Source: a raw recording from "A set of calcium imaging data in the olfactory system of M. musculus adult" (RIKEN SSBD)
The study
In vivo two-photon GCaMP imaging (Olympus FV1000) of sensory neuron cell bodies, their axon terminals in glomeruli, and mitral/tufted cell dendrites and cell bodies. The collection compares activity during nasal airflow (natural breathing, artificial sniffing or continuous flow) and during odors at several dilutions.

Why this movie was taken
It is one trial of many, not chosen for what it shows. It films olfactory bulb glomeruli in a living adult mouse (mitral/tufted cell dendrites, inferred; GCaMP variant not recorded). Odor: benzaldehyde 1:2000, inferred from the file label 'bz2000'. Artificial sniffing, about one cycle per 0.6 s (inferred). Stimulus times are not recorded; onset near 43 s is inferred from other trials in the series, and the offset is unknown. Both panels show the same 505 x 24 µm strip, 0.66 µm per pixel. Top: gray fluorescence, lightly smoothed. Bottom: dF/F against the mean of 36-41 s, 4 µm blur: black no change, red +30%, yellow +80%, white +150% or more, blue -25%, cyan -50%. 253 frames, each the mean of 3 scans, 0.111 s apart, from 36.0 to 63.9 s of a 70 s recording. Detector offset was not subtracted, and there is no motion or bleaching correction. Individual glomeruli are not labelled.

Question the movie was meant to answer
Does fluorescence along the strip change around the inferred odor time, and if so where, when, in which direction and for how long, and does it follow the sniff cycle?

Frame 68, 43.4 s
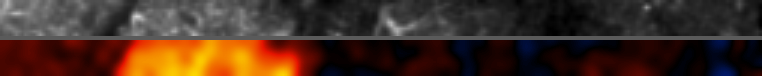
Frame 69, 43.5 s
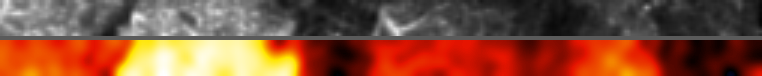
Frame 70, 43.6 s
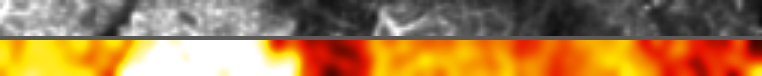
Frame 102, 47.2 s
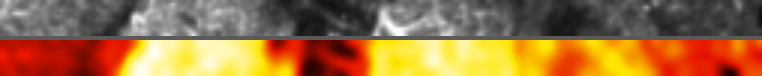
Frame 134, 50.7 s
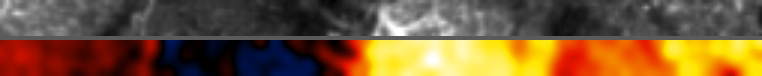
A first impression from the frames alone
Earliest, strongest responder reverses to lasting suppression while odor drive continues next door. Seen: it rises first (43.4 s), reaches the +150% display limit, fades sniff by sniff, is below rest by 51.3 s and stays about 8% or more under to 63.9 s. The neighbours pulse with each sniff until about 55.4 s. Known: sensory neurons adapt or enter depolarization block, and interneurons suppress tufts. Inference: one odor at one dose gives this glomerulus excitation then suppression, so its sign depends on when it is sampled. In another trial it dipped about 9% during increased airflow without being excited, which keeps inhibition plausible. A slow haemodynamic loss of light, not treated in the notes, could add to the plateau. It does not easily explain the sharp borders or the loss of sniff rhythm.

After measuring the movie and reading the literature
Smell response burns out, then sinks below rest
In one odor trial in a mouse's olfactory bulb, the region that answered first and most strongly faded over about a dozen sniffs to roughly 10% below its resting glow while four other regions still pulsed with each sniff, but why it faded was not tested.

What is not tested comes first: there is one odor trial, no repeat, no dose series, no sensory-axon imaging, no receptor block and no inert dye. The cause is therefore inferred.

What is seen is clear. Of five regions in this strip of mouse olfactory bulb, one (B) leads by about one frame, +58% at frame 68 against +9% or less, and is the strongest on the unclipped grey scale. Its sniff peaks fade from 395% to 21% over eleven sniffs. It crosses rest at 50.6 s and settles near -10%, beyond its two-sniff baseline range of -2.7 to +2.3%. The other 4 of 4 regions still pulse until 55.2 s, when B's rhythm is almost gone. The first reader's observation stands.

The sub-rest level is not special to B. Of four regions whose response ended, three finish below rest (A -14.6, B -10.0, C -14.9%) and one does not (D -0.1%). What sets B apart is reaching it about five seconds earlier, while odor was apparently still present.

The best reading is loss of excitatory drive, at about 55%. B shows no step when A, D or C stop, and stays flat as E declines, which argues against continuing inhibition from those neighbours. Several measurements go the other way. B's resting sniff rhythm is marginal here and absent from noise in the airflow trial. During increased airflow B reached the same percentage depth without being excited, although it was already low before the inferred onset and recovered afterwards. Active inhibition thus remains at about 25%.

Light loss or focus is unlikely to be the main cause: borders are sharp, in-plane shift is at most 0.2 µm, and other regions are at or above rest together. But the loss follows resting brightness, B's texture changes, and axial movement was not measured. Averaging cannot create the plateau. The excerpt hides whether B recovers, and its five-second baseline may not be typical.

I withdraw a stronger statement, that odor leaves A and B without sniff rhythm to the end of the film. Only A shows this clearly; its rhythm begins to return by 60.5-64 s, and D keeps about half.

The nearest paper opened, PMC8059884, already reports adapting and biphasic responses over 2-4 s in the same kind of dendrites, with suppression often following reduced glutamate. What remains is a longer example in one glomerulus. The source paper could not be opened and may plot this trial.

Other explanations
1) Active inhibition, from neighbours or a wider circuit (about 25%). For: the airflow dip without excitation, of equal % depth. Against: no step or relief when A, C and D stop or as E declines; the airflow dip lifts within about 2 s of its end and the odor plateau does not lift by 63.9 s. Rescaled by 1.35, the odor floor is lower than the airflow dip (0.118 against 0.136) and the loss maps correlate only at r 0.40. Long-lasting or unseen inhibition is not excluded.
2) Calcium or potassium after-effects of strong excitation (about 12%, could coexist). For: undershoot in A, B and C. Against: B, the most excited, undershoots less than A and C, and the airflow dip has no excitation.
3) Haemodynamic light loss, focus change or bleaching as the main cause (about 8%). For: loss scales with resting brightness; no inert dye; axial focus unmeasured. B's texture correlation with rest falls from 0.98 to 0.80-0.84: this speaks against uniform dimming but would fit a focus change as well as an activity change. Against: sharp borders, A falling about 16% within 1 s, D at rest and E high at the same time.
4) Odor delivery or sniffing stopping: rejected for the reversal, because 4 of 4 other regions pulse to 55.2 s. Odor concentration at B's receptors was not measured.

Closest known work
PMC8059884 (opened by passages): nearest. Glutamate and calcium imaging of mouse mitral/tufted dendrites. Same: strong adaptation at higher dose, biphasic excitation-suppression in 26 of 748 glomerulus-odor glutamate responses (3.5%), suppression mostly tracking reduced glutamate. Differs: odor of 2-4 s in the passages read, against about 12 s here. Left as new: only the long time course in one glomerulus, with reversal after about 7 s of odor and a plateau of at least 12 s.
PMC4585128 (opened by passages): a 30 s odor habituates glomeruli for minutes, attributed to sensory neurons. Differs: tests later pulses; no below-rest plateau in the passages read.
PMC11908152 (opened by passages): mitral/tufted glomeruli, benzaldehyde included; sensitive glomeruli give smaller responses at higher dose, modelled by inhibition. Differs: its authors say this is not rapid adaptation.
PMC8369031 (opened by passages): review of adaptation.
PMC6666444, Lecoq 2009, peripheral adaptation at high odor concentration in glomeruli: cited in PMC11908152 and PMC8059884; could not be opened and may cover this.

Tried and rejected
Sustained or single-frame in-plane drift and repeated frames: too small or absent. Global dimming: rejected, E +43% and D -0.1% late. Release from inhibition: no step in B, while the same measure shows A's 16% fall. Uniform dimming inside B: texture changes, but focus could do this too. Airflow dip and odor floor as one state: equal in %, different after rescaling, so undecided. Phase of B's swing: computed, not used, frames too coarse.
PROCESSING: three-scan averaging (0.111 s) cannot make a 12 s plateau, but limits the onset lead to about one frame. The 4 µm blur can soften borders and mix regions by a few µm, not 70 µm. The +150% clip hides B's peak. The single optical plane cannot tell loss of activity from axial movement. The excerpt starts at 36 s and ends at 63.9 s of 70 s: 'rest' is only 5 s, may itself be high, and recovery is unseen. Unsubtracted offset makes all % values too small.

